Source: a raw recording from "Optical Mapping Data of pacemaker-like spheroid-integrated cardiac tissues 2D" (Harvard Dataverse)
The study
The authors join pacemaker-like spheroids (source) to engineered tissues of neonatal rat ventricular cardiomyocytes (sink) and record calcium with a high-speed camera (MiCAM03, 256x256 pixels, 200 Hz, 30 s). A companion set pairs different source and sink modifications in 2D; two 3D samples were each recorded four times.

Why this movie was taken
It is the second of four successive recordings of one 3D tissue, begun about 38 s after the first, so it is a repeat and not a separate condition. Genetic modification and treatment are unknown. The tissue is a rounded rectangle with a neck and tab at right, the inferred spheroid site. Left panel: raw fluorescence, gamma 0.8. Right panel: dF/F of the same field, black 0 to white 0.3, brighter meaning higher calcium; the indicator is unknown. The excerpt covers 15 to 19 s: 400 frames, 10 ms apart, each averaging two camera frames, cropped and enlarged 2x. Pixel size is unknown. No stimulus is recorded (inferred unpaced). dF/F uses spatial smoothing and a running 3 s baseline, without camera offset subtraction or motion correction, so movement can alter edges; glow outside the tissue is probably scattered light.

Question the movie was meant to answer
How does calcium change over time and across the tissue and its attached tab in this excerpt?

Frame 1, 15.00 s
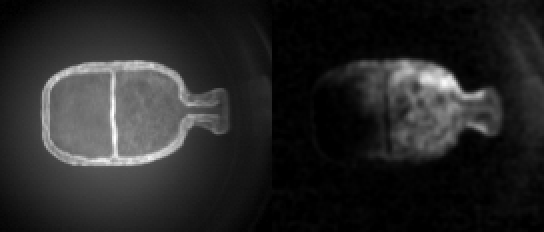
This engineered sheet of neonatal rat ventricular cardiomyocytes (the sink) is joined through a neck to a tab, the inferred seat of the pacemaker-like spheroid (the source). In cardiac muscle generally, depolarization passes from cell to cell through gap junctions. In each myocyte it opens L-type channels, and the calcium that enters triggers more release from the sarcoplasmic reticulum; pumps and Na/Ca exchange then clear it. A small source must supply enough current to excite a much larger sink, so a narrow neck is where a beat could fail or be delayed. With no stimulus recorded, the recording tests where activity starts, whether it crosses, and how regularly it repeats.

The tissue is already partway through a calcium transient. Calcium is raised in the neck, along the tab edges and through the tab-side half, most strongly at one shoulder beside the neck, while most of the far half is near baseline. A weak signal just past the bright dividing strand, on that same shoulder's side, is probably a front entering the far half, though one frame cannot exclude the tail of a retreating signal, or show that the tab fired first. Within the tab-side half, calcium is patchy, which may reflect uneven cell density or coupling. The strand's low dF/F may partly reflect its high resting fluorescence.

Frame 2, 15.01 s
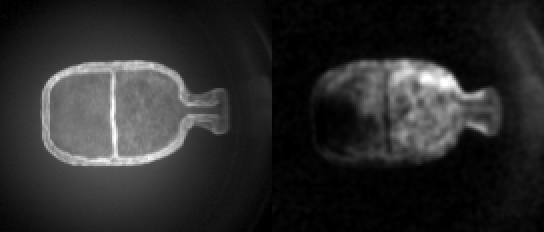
The far half is being excited: calcium is rising there as a front moves away from the dividing strand. This settles the earlier doubt, because a retreating tail would have faded, whereas the weak signal beyond the strand strengthens and spreads within 10 ms. The front covers a sizeable part of the far half in that time. That is far too fast for calcium diffusing between cells, so it must follow an electrical wave passing through gap junctions, with each myocyte releasing its own calcium as it is reached.

Activation is uneven. It leads on the bright shoulder's side and runs ahead along both margins, leaving the interior toward the far end at baseline. The rim may conduct faster because its cells are denser or better aligned, though movement of its bright edge could add to the signal. The tab-side half is itself still on its upstroke, gaining about a quarter in this step, while the neck arm on the shoulder's side and the tab end beside it barely change. That gradient is consistent with earlier activation there, but its onset was not seen.

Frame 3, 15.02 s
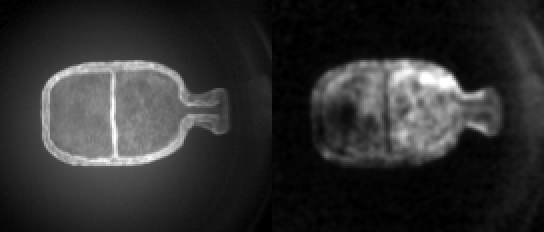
The wave is finishing its sweep of the far half, closing on the last resting cells from several sides. Calcium has risen along both margins and around the far corners, and a weaker rise has begun in the interior near the lagging margin, so the low-calcium region has shrunk to a core in the far interior, a small patch nearer the strand and a short stretch of the end wall. That pattern fits electrical fronts running ahead along the rim and then exciting the interior inward, as well as directly from the strand. Rim motion could still exaggerate the edge signal.

The patch near the strand looks darker than cells farther away, but its calcium began to rise before that of the far end wall and is climbing steadily. It is therefore weak rather than skipped, and the electrical wave need not have slowed there. Cells reached earlier in the far half are still brightening, as expected because sarcoplasmic reticulum release builds calcium over tens of milliseconds after the electrical front passes. The tab-side half is still climbing for the same reason, and the neck and tab are approaching their plateau, with no sign of recovery yet.

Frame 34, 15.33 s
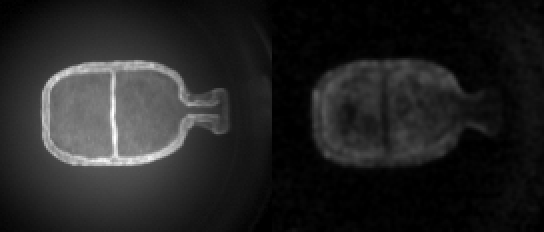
The whole tissue has completed one calcium transient and is now clearing it. Calcium peaked near 15.07 s, with both halves and the tab raised together, so the beat captured the entire sheet. The fall then took over 250 ms, far longer than the upstroke, as expected when SERCA reloads the sarcoplasmic reticulum and Na/Ca exchange expels the rest. Recovery roughly follows activation: the tab-side half dims while the far end wall and corners are still bright, and the neck and tab end closest to baseline. This supports earlier excitation at the tab side, though faster clearance there could contribute, and the site of initiation remains unseen.

The two dim areas in the far half, its interior core and the patch near the strand, stay weak even at the peak, the core reaching only about a third of its neighbours' rise. Their signal is smaller rather than merely late, probably from fewer cells or weaker release. No new wave appears during recovery.

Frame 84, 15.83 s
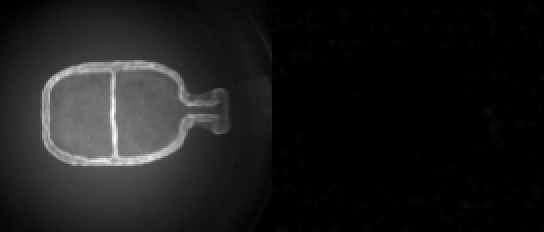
The myocytes of the sheet relax to diastole, having cleared the calcium of this beat, and the tab is just starting to stir again. The fall is steep at first and then tapers, with only a trace left at 15.66 s and essentially none by 15.75 s. A tapering fall is expected when SERCA and Na/Ca exchange slow as the calcium available to them drops. The neck and most of the tab empty first, while a faint signal lingers in the sheet and its rim. The two weak areas stay dim as their surroundings fade, supporting a smaller transient there rather than a late one.

The whole tissue is quiet at 15.76 s. From about 15.80 s, faint spots of calcium rise above noise in the outer tab, at its middle and at the end away from the bright shoulder's side, reaching roughly 0.5% dF/F by 15.83 s while the sheet and neck stay at rest. They may be the first calcium of pacemaker-like cells approaching their next beat; in isolated sinoatrial cells, local releases of this kind occur late in diastole (PMC6121616). Any purely electrical depolarization would escape this signal.

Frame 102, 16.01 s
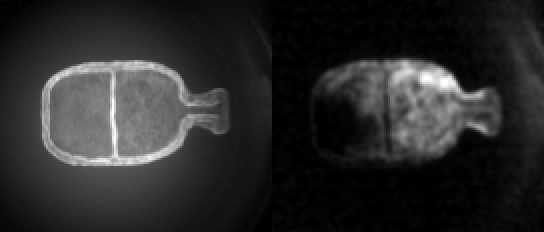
The tab starts the next beat and drives the sheet, answering the question left open earlier. While the sheet is still at diastole, the faint spots in the outer tab grow and join into a crescent by about 15.87 s, still only about 1% dF/F. The steep rise then begins at the tab end on the bright shoulder's side and its neck arm, from about 15.92 s, and is strong there by 15.95 s. The shoulder follows at about 15.96 s, and only then do the tab's other end and the other arm rise steeply. Excitation fans across the tab-side half by 16.00 s and is crossing the strand by 16.01 s, again leading on that shoulder's side.

The tab thus gives two signals: a slow, weak rise lasting roughly 0.1 s, then a full transient that leaves through one corner. The slow start and fast sweep fit a small source taking time to charge the larger sink. The slow rise could instead be pacemaker-like calcium release before firing, or weakly loaded cells that have already fired; calcium alone cannot separate these. The pattern closely repeats that at 15.01 s, giving a cycle near 1 s and suggesting a stable route of entry.

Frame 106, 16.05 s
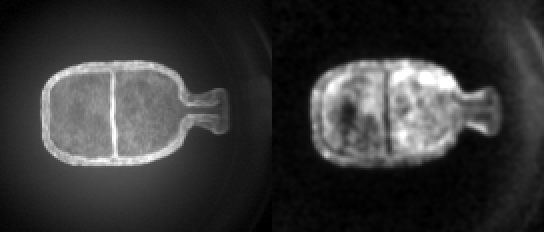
The second beat captures the whole sheet. The far half is recruited in about 20 ms: by 16.02 s calcium is rising along both margins and around the far corners while the interior and part of the end wall lag, and by 16.03 s nearly all of it has risen. After that the pattern stops moving and simply brightens in place through 16.05 s. Recruitment follows the electrical wave. The slower growth is probably sarcoplasmic reticulum release still building within cells already excited.

The tab-side half climbs further, but the neck and tab, which fired first, have levelled off, so peaks should follow the activation order. The interior core and strand patch are weak again in the same places, while their neighbours keep brightening. That points to fixed local differences, such as fewer cells or weaker release, rather than a chance failure of conduction. Matching stages of the two beats lie about 1 s apart.

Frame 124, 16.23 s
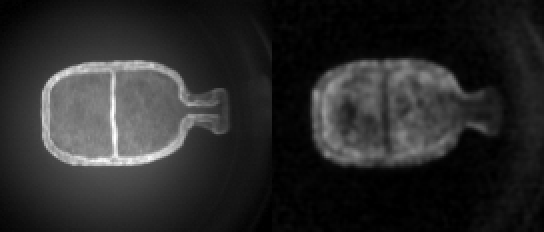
The myocytes have passed the peak of the second beat and are clearing their calcium, in the sequence expected from the last note. Near 16.08 s the far half is still gaining calcium, especially along its end wall and corner, while the tab is already dimming. By 16.11 s the tab-side half, including the bright shoulder, is falling while the far end wall stays high. By 16.23 s the signal is much reduced everywhere, lowest in the tab interior and toward the neck.

No edge retreats across the sheet; each region fades in place, as expected if every cell clears its own calcium, probably by SERCA reuptake and Na/Ca exchange. Earlier excitation at the tab side can explain the head start, though local clearance rates may differ too. One tab margin, opposite the bright shoulder's side, outlasts the rest of the tab because its transient is larger, about 0.13 against 0.09 dF/F; both have fallen to about 40% of their own peaks by 16.23 s, so its cells are not clearing calcium noticeably more slowly. The two weak areas keep their outlines as the surroundings fade, and no second wave interrupts recovery.

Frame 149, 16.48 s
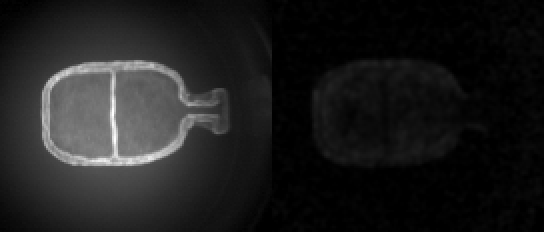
The myocytes are nearly back to diastole after the second beat, clearing calcium quickly until about 16.36 s and then more slowly, so only a faint trace remains across the sheet by 16.48 s. The signal roughly halves about every 0.1 s, losing less each time. This is the tapering expected when SERCA and Na/Ca exchange have less calcium to move.

Most of the patchwork fades in proportion: the strand patch stays darker than its neighbours while all dim together, and the far end wall gradually loses its lead. Cells across most of the sheet therefore probably clear calcium at similar fractional rates, and differ mainly in transient size and activation time. The interior core is an exception. Its small transient is also slower, still near 22% of its own peak at 16.42 s when other regions are at 14 to 18%, which hints at weaker calcium cycling there.

The tab interior and most of the neck reach baseline first, and the tab margin opposite the bright shoulder's side still holds a thin signal, mostly what is left of its larger transient. No new wave or local release appears, so the tab has not visibly begun another beat.

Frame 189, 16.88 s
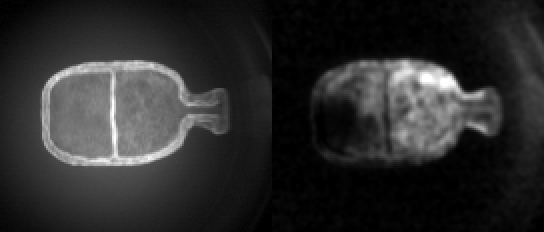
The tab starts a third beat and drives the sheet again, this time sooner. The sheet fades to about 1% of its peak by 16.68 s, and the thin signal on the tab margin goes with it. A faint patch of calcium appears in the outer tab at about 16.70 s, in its middle and the end opposite the leading arm, and becomes a crescent by 16.75 s. By 16.81 s the neck arm on the bright shoulder's side is active while the sheet is still at diastole, and by 16.88 s excitation fills the tab-side half and enters the far half on that side.

This frame matches the stage seen at 16.01 s, so the cycle is now about 0.87 s and the rhythm is not a steady 1 s. The time from first visible tab rise to strand crossing is about 0.15 s in both beats, and the last 0.06 s of it, from the leading arm onward, is unchanged. The shortening therefore lies before the tab's calcium rises, probably from faster diastolic depolarization in its cells, though calcium cannot show this directly. The repeated route supports a stable pathway through one arm, perhaps better coupled.

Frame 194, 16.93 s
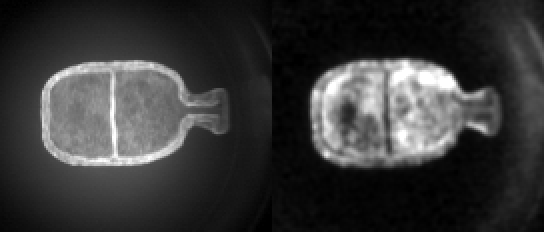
The third beat captures the whole sheet despite arriving early. The wave recruits the rest of the far half in about 20 ms: calcium is rising along its end wall and lagging margin by 16.89 s and almost everywhere by 16.90 s. The pattern then holds still and brightens in place through 16.93 s, most strongly inside the end wall and the corner on the bright shoulder's side, while the neck and tab have levelled off.

Recruitment takes about as long as in the second beat, so shortening the cycle to 0.87 s has not visibly slowed conduction. The myocytes' sodium channels have probably recovered fully at this interval, which places the rhythm change in the source rather than the sink.

The interior core and strand patch are weak a third time. At rest, the raw fluorescence of the far half looks fairly even there, which favours weaker calcium release over fewer cells, although scattered or background light could hide a density difference.

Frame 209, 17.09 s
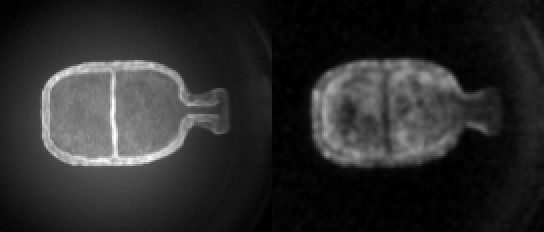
The myocytes pass the peak of the third beat and clear their calcium in the same order as before. Near 16.96 s the far half holds or slightly gains calcium, especially along the inside of its end wall, while the tab-side half begins to dim. By 16.98 s both halves are falling, and by 17.09 s the signal has roughly halved, lowest in the tab interior and neck and still relatively high along the far end wall. Each region fades in place, so this remains local clearance, probably by SERCA and Na/Ca exchange, offset by activation time.

This stage comes about 0.87 s after its match at 16.23 s, so the earlier beat has not visibly prolonged the transient; its duration at half height matches the second beat's to within a few milliseconds across the sheet. Peak calcium is also preserved, within a few percent in regions that do not clip, so the sarcoplasmic reticulum probably had enough time to refill. The tab margin opposite the bright shoulder's side again outlasts the tab interior, as its larger transient would produce.

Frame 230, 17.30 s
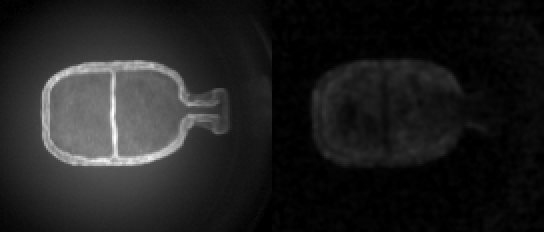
The myocytes are clearing most of the third beat's remaining calcium, and only a weak signal is left across the sheet by 17.30 s. The signal again roughly halves every 0.1 s, losing less in each step, much like recovery from the second beat. SERCA and Na/Ca exchange therefore probably remove calcium at about the same fractional rate despite the earlier beat. In heart muscle generally, adrenergic stimulation speeds both pacemaker firing and calcium reuptake. The similar decay gives no sign of that here and fits a rhythm change confined to the source, although a small change in decay could be missed.

The far end wall has nearly lost its lead, while the interior core and strand patch remain the weakest areas as everything dims together. The tab interior and most of the neck are close to baseline, and the tab margin opposite the bright shoulder's side again keeps a thin signal, the remainder of its larger transient. No new tab rise, wave or local release interrupts recovery.

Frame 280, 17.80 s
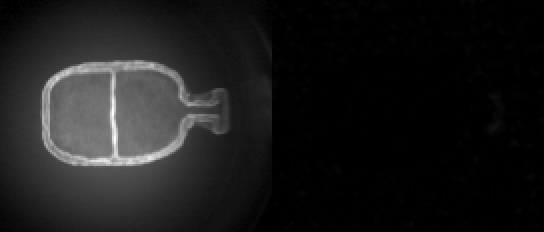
The tab is beginning a fourth beat while the sheet it drives is still in diastole. The myocytes clear the last of the third transient, leaving a trace at 17.47 s and essentially none by 17.63 s, and everything including the tab is quiet at 17.72 s. A faint spot then rises at the tab end opposite the leading neck arm from about 17.74 s, and by 17.80 s calcium forms a crescent along the outer tab, as before the last two beats, with no signal yet in the neck or sheet. Because the sheet is relaxed, its contraction is unlikely to be shifting this edge.

The tab rise comes about 1.05 s after the previous one (about 16.70 s), so the source has slowed again and the 0.87 s cycle was not the start of a steady acceleration. Most of the extra time is spent at rest, after recovery, which again suggests variable diastolic depolarization in the source. The early signal is strongest away from the leading arm, much as before the second beat, so the brightest slow calcium need not mark the exit route. Capture remains to be seen.

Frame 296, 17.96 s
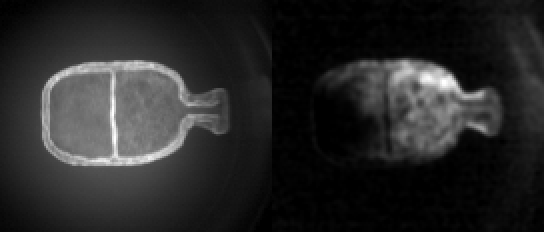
The tab's fourth beat crosses the neck and captures the tab-side half. Calcium stays confined to the tab at first, but from 17.85 s it strengthens at the end beside the leading neck arm, filling that arm by about 17.88 s. The earliest brightening at the opposite tab end therefore precedes the exit, perhaps because excitation creeps through weakly coupled source cells, though staggered calcium release could look the same.

The sheet then takes over. The wave reaches the bright shoulder by 17.91 s, fans out by 17.93 s and enters the far half on that side by 17.96 s. From the first tab rise to the strand takes about 0.19 s, longer than the 0.15 s of the last two beats, yet from the leading arm onward it again takes only about 0.06 s. The delay therefore arises inside the tab, not in the sheet.

The match to 16.88 s gives a cycle near 1.08 s, the longest so far, so the source is irregular while its route is stable. The patchwork in the tab-side half repeats that of earlier beats and does not follow resting brightness, which favours uneven calcium release over uneven loading or thickness.

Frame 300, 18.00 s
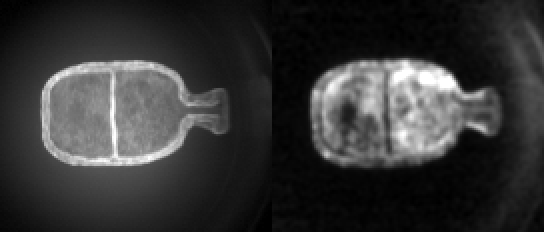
The fourth beat captures the whole sheet, so all three beats followed from their start in the tab have crossed the neck and spread throughout. The wave recruits the rest of the far half in about 20 ms: calcium is rising along both margins and around the corners by 17.97 s, then in most of the interior and end wall by 17.98 s. After that the pattern stays put and brightens through 18.00 s, probably as sarcoplasmic reticulum release builds in cells already excited, while the neck and tab barely change.

Recruitment takes as long after this 1.08 s cycle as after the 0.87 s one. Conduction in the sink therefore shows no visible dependence on interval over this range, leaving the irregularity with the source.

The interior core and strand patch are weak again despite the longer rest, which argues against incomplete recovery or store refilling as the cause. The far half's pattern is almost identical in every beat, although resting fluorescence in the core is about as bright as in its neighbours. This favours fixed local differences in calcium release, though scattered background light could still hide a lower cell density.

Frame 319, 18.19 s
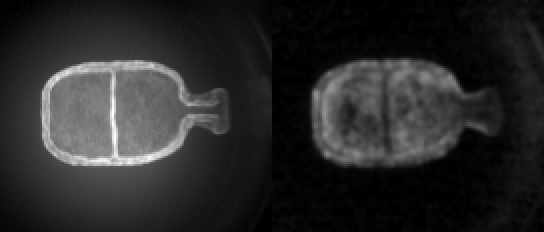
The myocytes reach the peak of the fourth beat and then clear their calcium, again in the order they were activated. Near 18.03 s the far half is still gaining calcium, most along the inside of its end wall, while the tab has levelled off. By 18.06 s the tab-side half is dimming, the end wall stays high until about 18.09 s, and by 18.19 s everything has fallen to a fraction of its peak, lowest in the tab interior and neck. Each region fades in place, probably through SERCA and Na/Ca exchange.

This stage comes about 1.08 s after its match near 17.10 s, the same as the cycle, so the longer rest has not visibly changed transient duration. Nor has it enlarged the release: where the signal does not clip, the peak is the same as in the third beat or a few percent lower. The stores were therefore probably already refilled at the shorter interval.

The sheet's patchwork fades without moving, as expected of fixed differences between groups of cells. The tab margin opposite the bright shoulder's side outlasts the tab interior for a third time, again in keeping with its larger transient.

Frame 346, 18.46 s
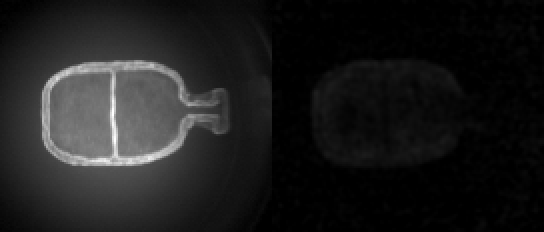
The myocytes clear nearly all the calcium left from the fourth beat, and only a trace remains across the sheet by 18.46 s. The signal again roughly halves every 0.1 s, as after the second and third beats, so the fractional clearance rate shows no visible dependence on the 0.87 to 1.08 s cycle. A near-constant fraction lost per step is what SERCA and Na/Ca exchange would give when working well below saturation, although the indicator's own response also shapes the curve.

The interior core, the strand patch and the small dim spots of the tab-side half hold their positions while their surroundings fade. Contraction should shift or reshape them as the tissue relaxes, so this favours fixed differences in calcium release, though small movements could be missed.

The tab interior and most of the neck empty first, and the tab margin opposite the bright shoulder's side again keeps a thin signal. No new tab rise is visible, so the source has not detectably begun a fifth beat.

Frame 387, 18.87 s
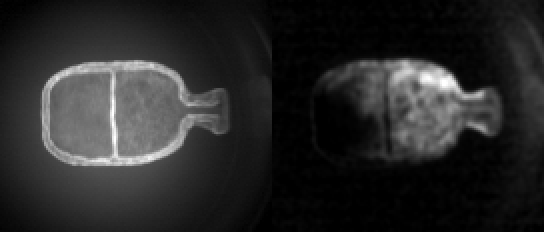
The tab starts a fifth beat, and the sheet follows through the same route. The myocytes clear the last calcium by about 18.67 s. From about 18.71 s a crescent barely above noise appears in the outer tab, where the earlier beats also began, though this time in its middle and leading half, with the opposite end staying dim. By 18.80 s the neck arm on the bright shoulder's side is clearly active while the sheet and the other arm are still at rest. By 18.87 s excitation fills the tab-side half and enters the far half, leading on that same side.

This stage comes about 0.91 s after its match at 17.96 s, so the four cycles run roughly 1.0, 0.87, 1.08 and 0.91 s. Alternation is possible, but four intervals cannot separate it from random variation. Tab rise to strand crossing takes about 0.14 s, some 50 ms less than in the fourth beat, so part of this shortening falls before the tab's visible rise and part within it. The source may be gathering itself faster, through diastolic depolarization or earlier calcium release. From the arm onward the 0.06 s transit is unchanged, and the repeated lead of one arm favours a fixed, better-coupled exit over a chance path.

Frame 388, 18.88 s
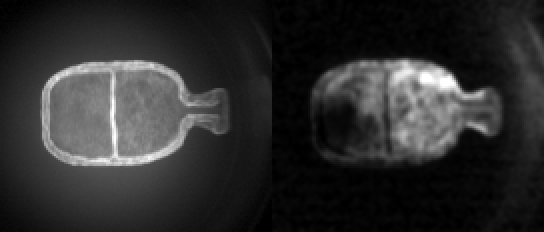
The fifth beat is sweeping through the far half, again by an electrical front that outruns any calcium diffusion. Within 10 ms, myocytes on the leading side brighten from the strand to the far corner, and calcium appears along the lagging margin and faintly on the end wall. The low-calcium region shrinks toward the end-wall and lagging-margin side. The tab-side half is still on its upstroke, gaining about a fifth, while the leading neck arm and its tab end are near their plateau, so the sheet is now propagating the wave itself.

A faint rise has begun within the remaining interior, but a dark strip survives just inside the end wall and lagging corner, between that interior and the rim. The same thin line was present at the peaks of earlier beats, when everything around it was active. It is therefore more likely a fixed boundary with little signal, perhaps sharpened by slight rim movement, than a place where fronts have yet to meet. Earlier beats became strong just inside the end wall, so cells there are probably late rather than weak. The strand patch differs: it is already outlined by brighter neighbours, as in every beat.

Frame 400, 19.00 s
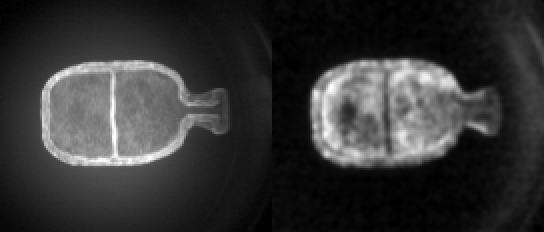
The fifth beat captures the whole sheet, and its myocytes then begin clearing calcium. The far half has risen almost everywhere by 18.90 s and brightens in place until about 18.94 to 18.96 s, as sarcoplasmic reticulum release probably builds. The tab-side half is already dimming by 18.96 s, and by 19.00 s both halves are falling, with the tab interior and neck lowest, so clearance again follows activation order.

Cells inside the end wall become among the brightest, confirming they were late rather than weak. The thin dark line along the rim's inner edge persists through the peak and into recovery, as a fixed boundary would. The interior core and strand patch are weak a fifth time. Peak calcium in regions that do not clip matches the earlier beats within a few percent, so the sink responds alike whatever the interval.

All four beats whose start was seen began in the tab and captured the sheet, supporting an irregular source with a reliable route into the sink.

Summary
The tab, the inferred pacemaker-like spheroid site, acts as source and the cardiomyocyte sheet as sink. Five calcium transients occur. The first is already under way at 15.00 s, so its origin is unseen. The next four start as a faint signal in the outer tab, about 1% dF/F or less, at about 15.83, 16.70, 17.75 and 18.71 s. A steep rise then begins at one neck arm and the tab end beside it, and spreads to the shoulder, the rest of the tab and other arm, the tab-side half and, beyond the strand, the far half, reaching the stages shown at 16.01, 16.88, 17.96 and 18.87 s.

From tab rise to strand crossing takes about 0.14 to 0.19 s, longest in the longest cycle. From the leading arm to the strand takes a constant 0.06 s, and the rest of the far half is recruited in 20 to 25 ms. That speed implies electrical propagation, probably through gap junctions, with each myocyte releasing its own calcium. Calcium peaks within about 0.1 s of crossing, then roughly halves every 0.1 s, probably through SERCA and Na/Ca exchange. The sheet is at or within about 1% of baseline when the tab next rises. The fifth transient is just past its peak at 19.00 s. Cycles last about 1.0, 0.87, 1.08 and 0.91 s.

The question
The movie answers the question clearly for sequence and partly for mechanism. Calcium rises and falls as discrete whole-tissue transients, about one per second, separated by quiet diastole in the sheet. Each seen onset begins in the tab and captures the sheet without failure: 15.83 to 16.05, 16.70 to 16.93, 17.75 to 18.00 and 18.71 to 18.94 s. The frame at 16.01 s shows the front entering the far half; 16.93 and 18.00 s show full capture; 19.00 s shows recovery beginning at the tab side. Peak size, where not clipped, and duration at half height stay within a few percent from beat to beat. The movie cannot show voltage, confirm the tab cells' identity or prove the tab is required. No untreated comparison is available, so no modification can be judged.

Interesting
Intervals vary from 0.87 to 1.08 s, while the route, transit from the arm, recruitment and transient size barely change. The source is probably irregular and the sink reliable. Most of the variation precedes the visible tab rise, but up to about 50 ms of it lies within that slow rise. In isolated sinoatrial cells, variable timing of local calcium release contributes to variable cycle length (PMC3695077), and something similar may act here. Excerpts of the three other recordings show the same route in every beat followed from its start, with cycles of 0.93 to 1.11 s and no clear alternation, so chance variation is likelier. The full 30 s recordings, plus voltage mapping with a funny-current blocker, would test this.

The neck arm on the bright shoulder's side leads in every seen onset, although the earliest faint tab signal lies at the tab's middle or opposite end, never first at the leading end. A fixed, better-coupled exit from a wider source is plausible; I am confident of the lead, not the cause. TBX18-induced pacemaker spheroids need reduced coupling and physical separation from the ventricular cells they drive (PMC6864514), so a narrow exit may help rather than hinder. Faster voltage imaging, connexin-43 staining and cutting either arm would test it.

The far-half core and strand patch stay weak in all five beats, even after the longest rest, and the core's transient is also slightly longer. Weaker calcium release seems likelier than incomplete recovery, with moderate confidence; low density or scattered background remain possible. Ratiometric imaging under blebbistatin, a caffeine pulse and cell staining would separate these.

